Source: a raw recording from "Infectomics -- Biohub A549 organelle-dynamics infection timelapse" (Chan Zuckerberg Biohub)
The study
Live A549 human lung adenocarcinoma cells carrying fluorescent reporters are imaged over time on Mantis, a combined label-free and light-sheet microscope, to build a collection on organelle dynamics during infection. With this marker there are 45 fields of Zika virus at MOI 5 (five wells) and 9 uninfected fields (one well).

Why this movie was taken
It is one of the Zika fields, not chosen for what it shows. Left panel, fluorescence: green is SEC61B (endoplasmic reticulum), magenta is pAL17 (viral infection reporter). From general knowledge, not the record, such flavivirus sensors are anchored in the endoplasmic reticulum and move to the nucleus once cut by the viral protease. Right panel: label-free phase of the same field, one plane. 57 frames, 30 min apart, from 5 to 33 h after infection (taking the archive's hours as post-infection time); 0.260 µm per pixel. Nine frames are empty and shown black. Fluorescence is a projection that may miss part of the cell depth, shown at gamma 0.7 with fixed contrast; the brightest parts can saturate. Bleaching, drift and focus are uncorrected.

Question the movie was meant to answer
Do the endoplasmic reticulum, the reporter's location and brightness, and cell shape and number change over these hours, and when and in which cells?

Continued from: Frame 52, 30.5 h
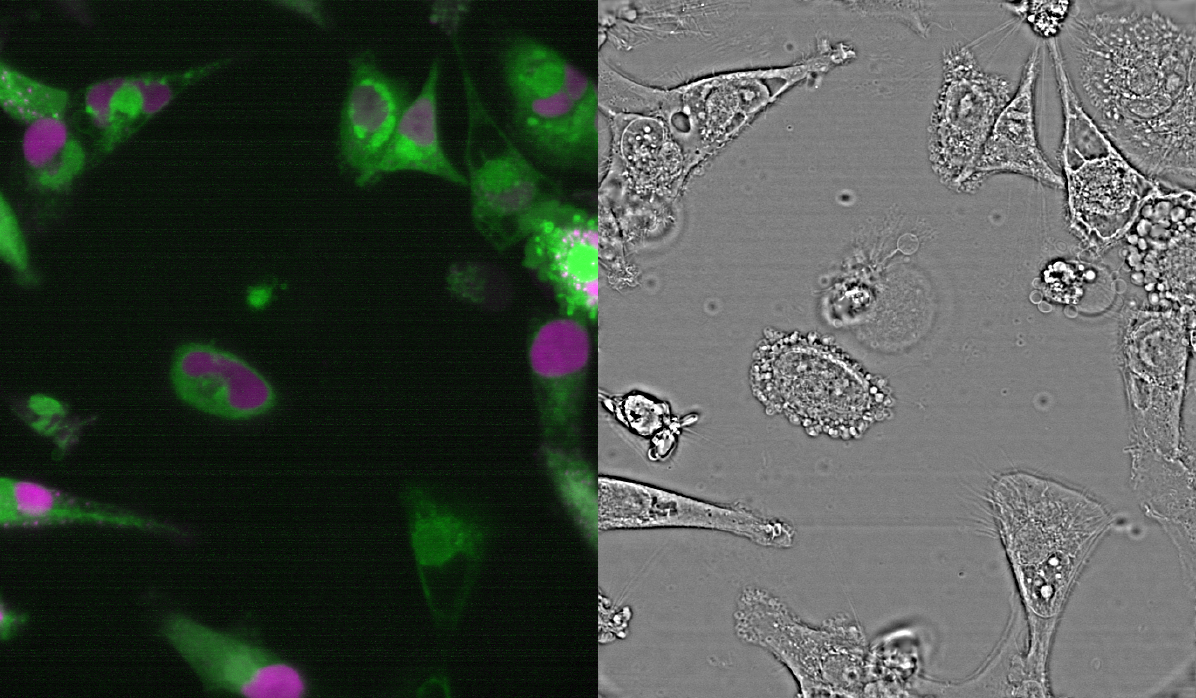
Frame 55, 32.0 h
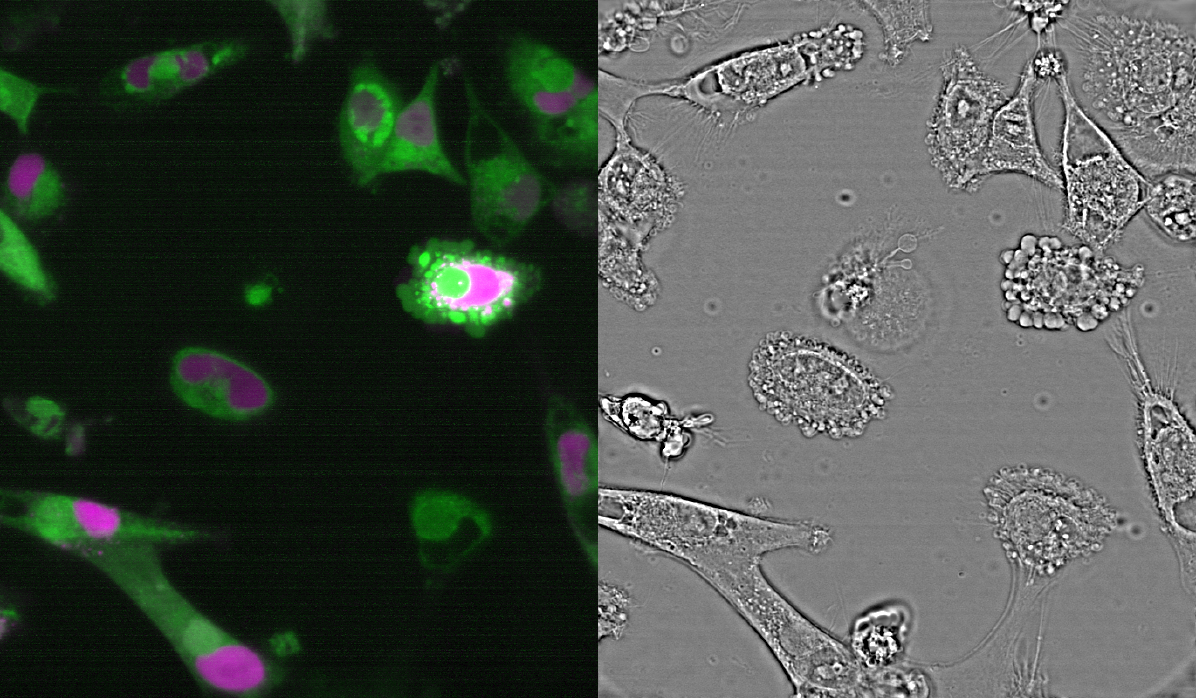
The right-edge high expresser is contracting in cycles rather than simply dying. It goes from blebbed at 30.5 h to smooth and elongated, crawling inward, by 31.5 h, then snaps back into a blebbed body by 32 h around a bounded nucleus. Its brightness at 30.5 h was therefore not just rounding, because it stays intense when spread. It repeats, at much higher expression, the pattern seen in other cells since about 12 h: a dense SEC61B ball indenting a nucleus rich in pAL17. That fits Zika remodelling plus protease cleavage. Overexpression may enlarge the ball, and the cell came into view already changed, so its own timing is unknown. The pAL17-positive corpse in its path is no longer distinguishable, perhaps displaced or covered.

The SEC61B-rich ER-ball cell draws in its lamella and blebs by 32 h, its mass intact; it still has no readable reporter. The vacuolated upper-left cell also shortens and blebs, leaving fibres. Some cells still migrate: the bottom cell extends to meet its lower-left neighbour by 31.5 h, though both have strongly nuclear pAL17.

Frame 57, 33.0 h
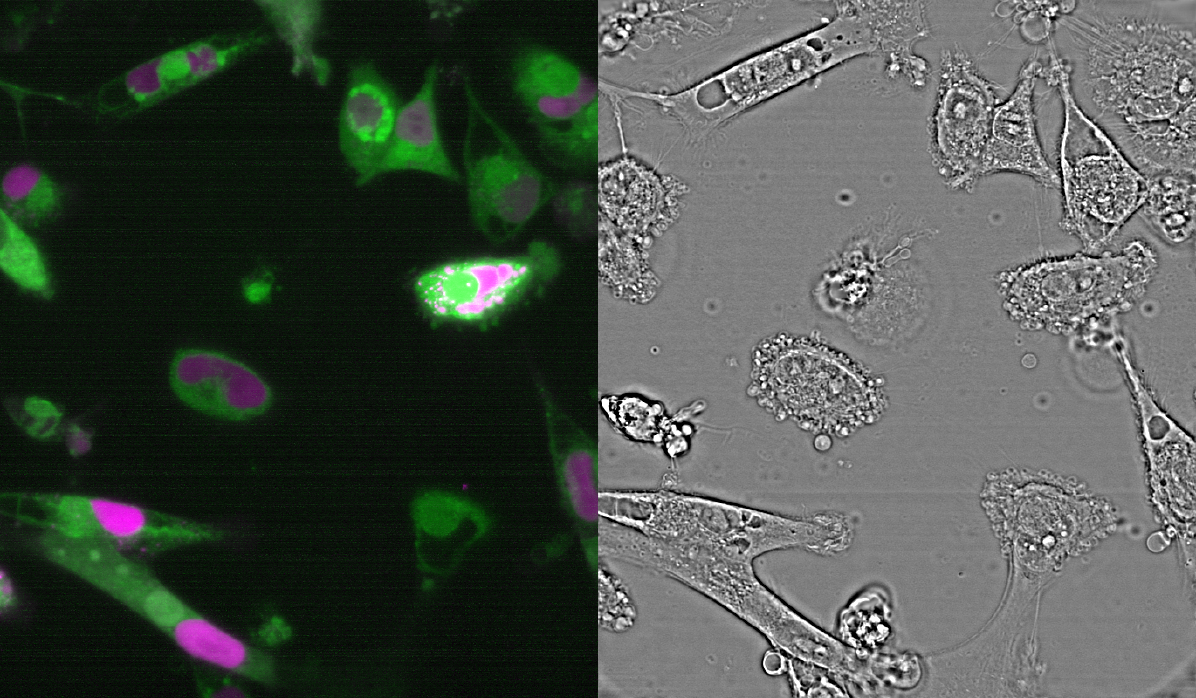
The high expresser completes another contraction cycle. It is still covered in blebs at 32.5 h, but by 33 h it has resorbed most of them and pushed out a small lamella, while its SEC61B ball stays intact and its intensely pAL17-positive nucleus appears to bend around it. Changing cortical tension probably drives this. The vacuolated upper-left cell also loses its blebs and lengthens while keeping large clear spaces, so vacuolation and blebbing are still compatible with survival. The former SEC61B-ring cell keeps blebbing around an intact two-lobed nucleus.

The SEC61B-rich ER-ball cell recovers a ruffled edge. In the lower-left cells pAL17 remains strongly nuclear; one nucleus is now more than six times its cytoplasm, so these cells were switched well before this and change little now.

Over the movie, early division gave way to nuclear pAL17, ER masses, reversible blebbing and scattered death. The pAL17 switch was gradual, spread over several hours in each cell, rather than abrupt. Uninfected fields of the same experiment keep dividing to the end, with pAL17 in the cytoplasm and no comparable ER masses, so Zika is the best explanation for the sequence.

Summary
These A549 cells pass from growth to a visible infection response, then to stress and loss. From 5 to 10 h they migrate and divide, with SEC61B-labelled ER mostly meshed through the cytoplasm and pAL17 largely overlapping it. I followed about seven divisions, the last finishing near 13 h; nuclear pAL17 spills out at mitosis and refills the daughters. From about 8 h in the earliest cell, and in most readable cells by 12 to 17 h, pAL17 moves gradually from cytoplasm to nucleus. From about 10 h SEC61B gathers into dense masses beside indented nuclei in many of the same cells. Most masses persist as cells stretch and retract, though some spread or fragment. Probable deaths begin at 14.5 h and become more frequent after 24 h, while other cells bleb and recover. By 33 h the chain is sparse, with corpses and shortened or vacuolated cells.

In other work Zika concentrates ER into perinuclear replication compartments, seen as scattered clusters from about 16 h that merge into large masses by about 28 h (PMC10754076). A comparable dengue reporter begins entering nuclei near 8 h and keeps rising (PMC9640912). This field matches both in kind, with the ER masses here appearing somewhat earlier.

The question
Largely answered. Reporter location changes clearly. In tracked cells nuclear pAL17 rises from about 0.6 to 0.9 of the cytoplasm at 5 h to two or three times it between 12 and 17 h, while cytoplasmic signal falls. The local correlation of pAL17 with SEC61B drops from 0.83 to about 0.1 by 20 h. Two other Zika fields from different wells change the same way, to differing extents. Three uninfected fields do not: correlation stays near 0.8, nuclei stay at about half the cytoplasm, cells keep dividing to 33 h, the culture fills in, and no comparable ER balls appear. Falling total brightness is partly bleaching, which cannot raise the nuclear share. The response is uneven: the SEC61B-ring cell shifts only after about 20 h, and a SEC61B-rich upper-left cell keeps cytoplasmic pAL17 and meshed ER at least to 23 h. Cells with no visible pAL17 simply lack a readout. Attached cells are fewer at 33 h, though migration contributes. The uninfected fields come from one well and may overlap, so well effects are not fully excluded.

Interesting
1. Division stops before most deaths: I saw none completed after about 13 h, as nuclear pAL17 becomes widespread, whereas uninfected cells imaged the same way still divide at 27 to 33 h. Imaging damage is therefore unlikely; infection probably blocks cell-cycle progression, as reduced proliferation in Zika-infected neural progenitors suggests (PMC5180086). Moderate confidence. Add a cell-cycle reporter and ask whether cells stop before or after pAL17 enters the nucleus.

2. Dense ER bodies sit in nuclear clefts in cells whose pAL17 is nuclear, and one outlived its cell. Viral replication compartments are the leading reading; SEC61B aggregates are less likely because uninfected SEC61B-rich cells lack them. High confidence that they occur, moderate on identity. Stain for double-stranded RNA and NS3 with untagged ER markers, then use correlative electron microscopy.

3. At least three cells that died (the mid-chain cell, the upper-row cell and the intruder) had shown nuclear pAL17 for hours, yet others with equally nuclear reporter bleb, recover and crawl to the end. Cleavage therefore marks infection but does not set the time of death. High confidence in reversible blebbing, low in its cause. Combine a caspase reporter and membrane-impermeant dye with ROCK or caspase inhibition.

